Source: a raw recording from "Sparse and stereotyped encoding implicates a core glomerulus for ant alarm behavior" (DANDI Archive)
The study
The authors image odour-evoked calcium signals in the antennal lobe, the brain's first smell centre, of living clonal raider ants (Ooceraea biroi). They ask how alarm pheromones are represented across glomeruli and how alike this is between individuals. Alarm pheromones, general odorants and a paraffin oil control were given.

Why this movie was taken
It is one of many recordings, from the one-sided alarm pheromone set. A worker 97-104 days into adulthood, expressing GCaMP6s in olfactory sensory neurons (ObirOrco-QF2, 15xQUAS-GCaMP6s), received 48% 4-methyl-3-heptanone from 2.3 to 7.3 s. Right antennal lobe, two-photon; up is lateral and right anterior, though the picture may be rotated or mirrored. Left panel: fluorescence at fixed contrast, dim planes brightened. Right panel: rise over the first two volumes, largest dF/F among planes, black 0% or less to white +202%; falls are not shown. Maximum projection of 8 of 33 planes (35-140 µm deep), so depth is lost. 40 frames about 1.2 s apart, 0 to 47.18 s; 0.385 µm per pixel. Sideways shifts were corrected per plane; tissue movement or depth drift can still cause speckle, patches or bright edges on the right. Not chosen for content; may be uneventful.

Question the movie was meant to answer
Does fluorescence in the antennal lobe change around the odour pulse, and if so where, when and for how long?

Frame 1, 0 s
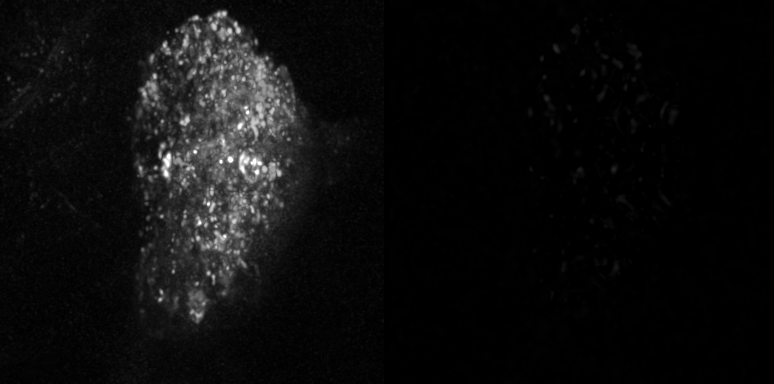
The antennal lobe is where the ant's olfactory sensory neurons end: their axons run in from the antenna and, in insects generally, those carrying the same receptor converge on one glomerulus, where they synapse onto projection neurons and local interneurons. Clonal raider ants have roughly 500 glomeruli, so the lobe is a dense, finely divided map. Here GCaMP6s sits only in Orco-expressing sensory neurons, so the signal reports calcium in their axons and terminals, the lobe's input rather than its output. When odorant opens receptor–Orco channels in the antenna, spikes reach the terminals, voltage-gated channels admit calcium, and GCaMP6s brightens, then fades over a second or more as calcium is cleared.

The 4-methyl-3-heptanone pulse, due at 2.3 s, tests which glomeruli an alarm pheromone recruits, and whether few or many.

For now the lobe is unstimulated. Its terminals show resting fluorescence across a sharply bounded neuropil, with bright puncta that may be dense axon endings, high resting calcium or indicator aggregates; brightness alone cannot separate these. The rise map holds only faint, scattered flecks and no filled glomerulus, but this volume belongs to its own baseline, so near-zero change is expected and the flecks are probably slight tissue movement.

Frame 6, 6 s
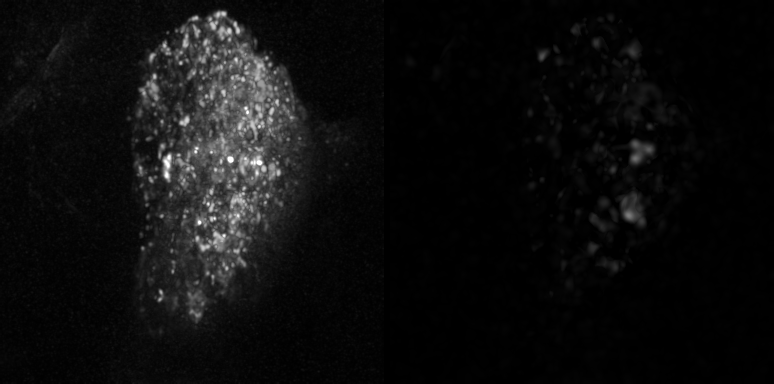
Sensory terminals in a few glomeruli are now taking up calcium, probably because 4-methyl-3-heptanone has opened receptor–Orco channels in the antenna and spikes are arriving in the lobe. One compact patch near the middle of the lobe appears faintly at about 5 s; by 6 s it is stronger, a second patch lights up medial to it, and a small one begins to rise at the posterolateral edge. The filled shapes of the first two fit one or a few adjacent glomeruli each, while most of the lobe stays near baseline: recruitment looks sparse so far. Weak flecks beside the second patch could be small neighbours or movement.

The rise comes about 2.5 s after nominal odour onset. Odour travel to the antenna, slow receptor recruitment and GCaMP6s kinetics could all contribute, and these frames cannot separate them.

The faint, broad rise in the anterior lobe began abruptly at about 2 s and has barely grown since. Part of that step is built in, because the first two volumes are the baseline, and a bright resting cluster dimmed at the same moment, so a small depth shift is likelier there than odour input.

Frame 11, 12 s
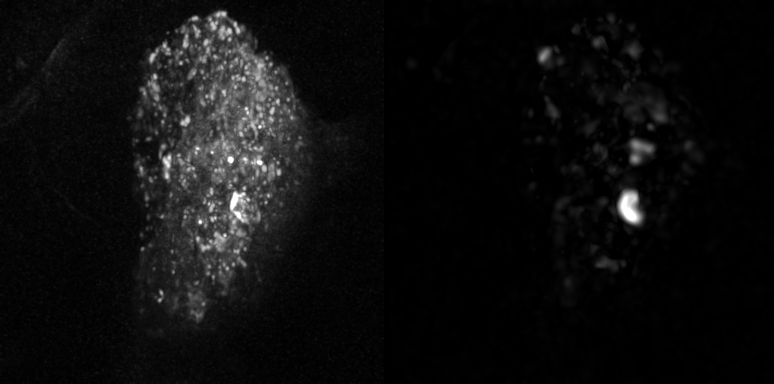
Sensory terminals in one small territory now dominate the response. Their calcium signal climbs steeply from 6 to about 10 s; the lateral arm of this crescent, about 13 µm long, then levels off, while its medial end is still creeping up at 12 s with its core already at the display ceiling. The same crescent stands out in the raw fluorescence. The three-lobed patch beside it nearly levels off by about 7–8 s at a lower level, and the small posterolateral patch strengthens by 8 s and reaches a plateau near 11 s. A fainter patch at the anterior margin, level with the three-lobed one, joins at about 7 s and holds, so at least four territories are active. Most of the lobe still responds little, so recruitment remains sparse; the weak flecks beside the crescent at 6 s mostly faded within a volume and were probably movement.

The dominant terminals keep brightening for nearly 5 s after the nominal odour end at 7.3 s. If odour reaches the antenna about as late as the response began, roughly half of that time could still be true stimulation. The rest suggests continued calcium entry from lingering odour or sustained receptor firing, or slow indicator kinetics. The crescent may be terminals concentrated in a glomerulus's outer layer, or two adjoining glomeruli.

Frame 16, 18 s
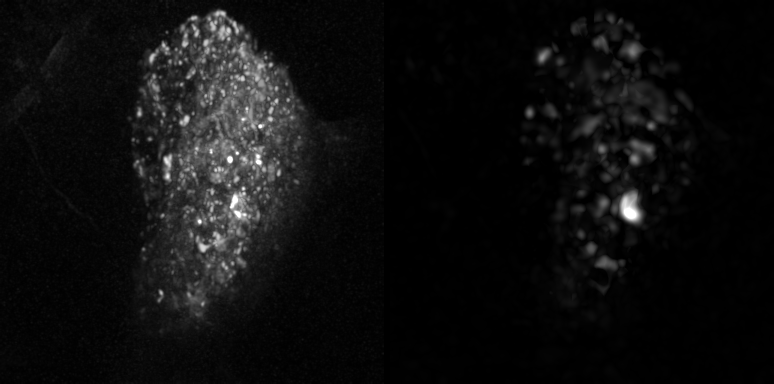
The dominant terminals have begun to recover unevenly: between about 13 and 18 s the lateral arm of the crescent dims in uneven steps, losing roughly a quarter of its rise, while its medial end stays near the top of the scale. More than 10 s after nominal odour end, this outlasts what GCaMP6s decay alone would usually give, so residual odour or continued receptor firing probably still drives calcium entry as clearance starts to win. The unequal fading could mean two adjoining glomeruli with different kinetics, or one glomerulus sliding through focus. The faint patch at the anterior margin recovers first, falling by about half at 14–15 s. The three-lobed patch dims only slightly, and the posterolateral patch persists.

The many small flecks that build up across the lobe from about 15 s are probably not new recruitment. They spread through the whole neuropil rather than filling discrete glomeruli, while resting puncta change and a thin fibre outside the lobe becomes clearer, all of which fits depth drift. The flecks also step up at 14–15 s and again at 18 s, just when the margin patch and then the lateral arm drop, so drift may contribute to both losses.

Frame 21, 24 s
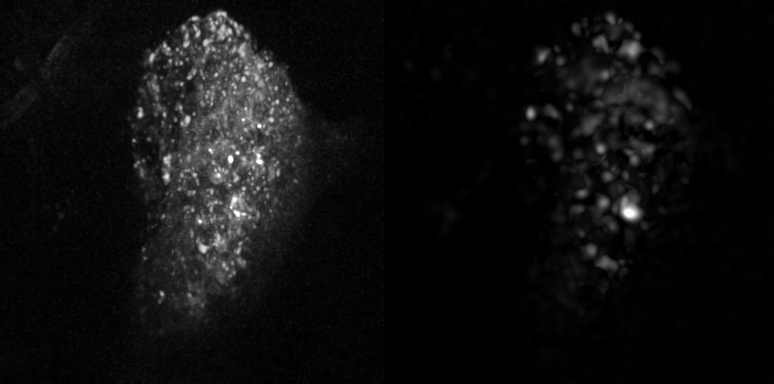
Calcium clearance is now overtaking entry in all the responding terminals, but not at the same rate. From 18 to 24 s the crescent's lateral arm loses almost half of its remaining rise, while the medial end loses only about a fifth. What is left is mainly a compact medial spot, its shrinking core still at the top of the scale almost 17 s after the nominal odour end. The three-lobed patch, which had barely dimmed before, now fades clearly into its surroundings, and the posterolateral patch weakens too.

The slow fall in the medial spot probably reflects continued receptor firing, perhaps from odour lingering around the antenna, or slow calcium handling in those terminals. Different recovery rates would fit separate glomeruli, each with its own receptor input, but this projection cannot show that.

Tissue drift remains a serious alternative. The thin fibre outside the lobe, clear at 18 s, fades and other fine structures appear near it beyond the neuropil, while the flecks and the broad anterior haze grow by roughly 40% as the discrete patches fade. No new glomerulus is convincingly recruited.

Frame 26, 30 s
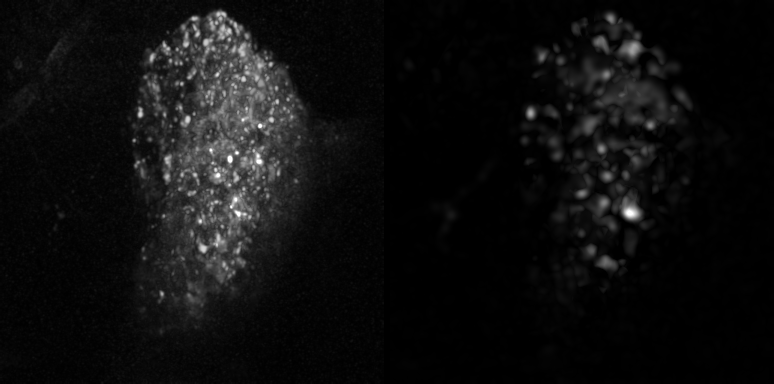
The odour response has settled into a slow tail. From 24 to 30 s the compact medial spot still looks near the top of the scale, but its terminals keep losing calcium signal: the rise across the medial end falls by about a sixth and the core that reaches the display ceiling shrinks by more than half, about 23 s after the nominal odour end. The remnant of the crescent's lateral arm fades faster, by roughly a quarter.

If the spot is all calcium, its terminals are clearing it only slightly faster than they admit it, probably because of prolonged receptor firing. The flecks around it, which never tracked the odour, are by contrast still brightening slightly. Some of the spot could nevertheless be a bright resting structure that moved into place as the tissue settled at a new depth, left over as the true response decayed.

A faint elongated patch just medial to the spot, which had been emerging since about 14 s, strengthens slightly by 27 s and persists. It began and grew alongside the flecks and long after the pulse, which fits drift better than a newly recruited glomerulus. The anterior haze has stopped growing.

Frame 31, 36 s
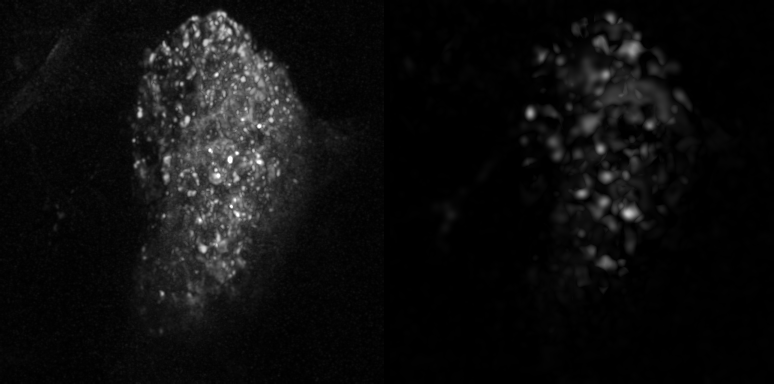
Calcium clearance continues in the last strongly responding terminals and now becomes obvious. The medial spot falls steadily through 36 s, by about a quarter, with its quickest step between 33 and 34 s, and shrinks to a core only moderately brighter than its neighbours. The remnant of the crescent's lateral arm beside it has almost merged into the background.

Most flecks around the spot stay nearly constant meanwhile, so a general loss of signal or uniform bleaching would not explain a decline confined to this site. That makes it more likely that at least part of the spot was a real, very slow odour response, with sensory firing probably falling as residual odour clears. Local movement could still contribute, especially to the step at 33–34 s, and what remains nearly 29 s after nominal odour end may be partly a displaced resting structure.

The broad anterior haze holds its level and shape. A plateau that continues while the odour response fades still fits drift better than new recruitment.

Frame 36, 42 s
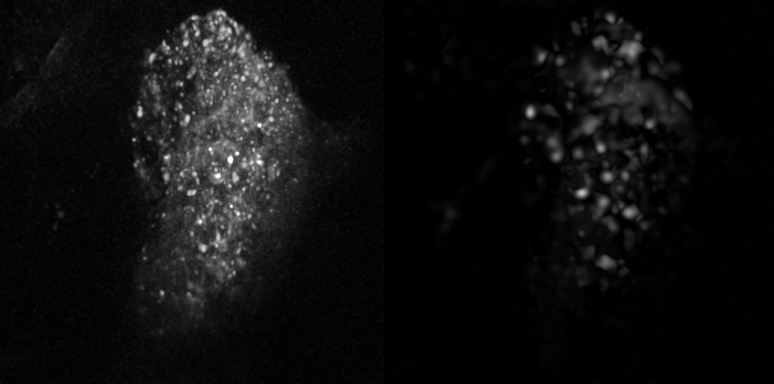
Calcium in the last strongly responding terminals keeps falling toward rest. Between 36 and 42 s the rise across the crescent's medial end drops by more than a third, with no sudden step, until the spot no longer stands out from the surrounding flecks, about 35 s after the nominal odour end. Most of those flecks hold nearly steady, and a bright one posterior and lateral to the spot even gains a little. This strengthens the case that a real odour-driven component is decaying here, probably as the last receptor firing subsides and the terminals pump out calcium, although a local shift in depth is not excluded.

The spot's remaining rise is now similar to that of flecks that never followed the odour, so it cannot be read as continuing activity.

The broad anterior haze does not change measurably. Nothing ties it to the odour pulse; a tissue depth slightly different from baseline still explains it better than new recruitment, and no other discrete territory switches on.

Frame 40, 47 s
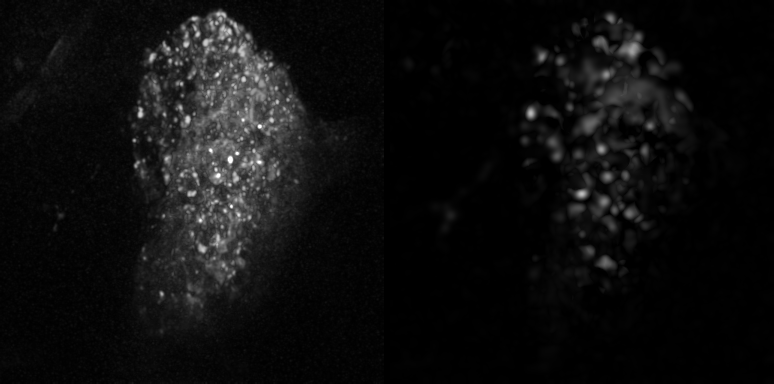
Most responding sensory terminals are now close to the quiet state they had before the odour. From 42 to 47 s the last strongly responding site, the medial spot, loses a little more signal, and no new discrete territory switches on. Almost 40 s after the nominal odour end, calcium entry there has probably fallen close to its resting rate. The posterolateral patch is the exception: it faded to about half of its peak and has then stayed up, even rising slightly, so what remains there is probably a displaced resting structure rather than response.

The lobe does not return to a blank rise map. Flecks throughout the neuropil keep their positions and nearly their brightness, and the anterior haze persists with only slight changes of outline. Because neither rose and decayed with the odour, both are best explained by tissue lying at a slightly different depth from baseline, although a slow change in resting calcium within the haze cannot be excluded.

Over the recording, then, the clearest evidence is for sparse input: a few small territories rising within seconds of 4-methyl-3-heptanone and recovering at different rates. This fits published whole-lobe imaging, in which the compound drove a median of two glomeruli in two-month-old workers (PMC11265976). One trial alone cannot separate true kinetics from drift, or show how constant this pattern is between ants.

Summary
Olfactory sensory neurons carry odour information from the antenna into the antennal lobe, where axons sharing a receptor generally converge on one glomerulus. GCaMP6s here reports calcium entering those axon terminals, the lobe's input. Before the pulse (0–2 s) no territory responds. About 2.5 s after nominal odour onset, terminals in a mid-lobe patch begin taking up calcium, and by 6 s a second, more medial patch and a small posterolateral one join. The medial patch becomes a crescent that dominates by 8 s and climbs until about 12 s, beyond odour end at 7.3 s. The mid-lobe patch levels off lower, and a faint patch at the anterior margin is active from about 7 to 14 s. Recovery is uneven: by 24 s the mid-lobe patch has largely faded and the crescent has shrunk to a medial spot, which declines steadily from about 18 s and merges with nearby flecks by 42 s. Drift probably explains the flecks, the anterior haze and the posterolateral remnant at 47 s.

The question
Largely answered. Fluorescence does rise after odour onset, most clearly in the medial crescent, which is visible in both raw fluorescence and the rise map at 12 s. Smaller rises occur in the mid-lobe, posterolateral and anterior-margin patches, while most of the lobe shows no clear odour-locked change. Onset is at about 5 s. The mid-lobe patch lasts until roughly 24 s and the medial site until roughly 40 s. A second recording of the same odour in this ant shows all four sites with similar timing, and a paraffin oil recording from another ant shows scattered flecks but no compact patch that rises and recovers with the pulse. Drift obscures weak responses, the map hides decreases and clips the crescent's peak, and the projection omits 25 planes and merges depth. The number of glomeruli and their exact durations therefore remain unresolved. Published imaging also found a sparse response, a median of two glomeruli in two-month-old workers (PMC11265976).

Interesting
1. Medial terminals keep gaining calcium for nearly 5 s after nominal odour end and recover over some 30 s. Late delivery could explain about half of the late growth; lingering odour, sustained receptor firing or slow calcium clearance could explain the rest. I am fairly confident of both the late growth and the long tail, because the repeat recording also has a slow tail at this site. Vapour measurements at the antenna, antennal recordings and shorter or weaker pulses would help separate these causes.

2. The crescent's lateral arm fades before its medial end, and does so in the repeat recording too, which makes chance drift a weaker explanation. This could mean adjoining glomeruli with different receptors, or regional differences within one glomerulus. Confidence is moderate for the unequal fading and low for its cause. Single-plane traces with three-dimensional motion correction and a glomerular boundary label would test it.

3. The crescent's site also responds to 4-methyl-3-heptanol in this ant, alongside a second site just anterior to it that the ketone does not clearly drive. That resembles two published alarm glomeruli, one activated by both compounds and one not by the ketone (PMC11265976), but matching them here is a guess. Registration to an atlas would settle it.

4. The anterior haze rises until about 23 s and persists to 47 s, without odour-like timing. Drift is likeliest, but a slow change in resting calcium, perhaps from modulation of the terminals, is possible. Confidence is low. Paraffin oil trials in this ant and a co-expressed calcium-insensitive fluorophore would distinguish them.

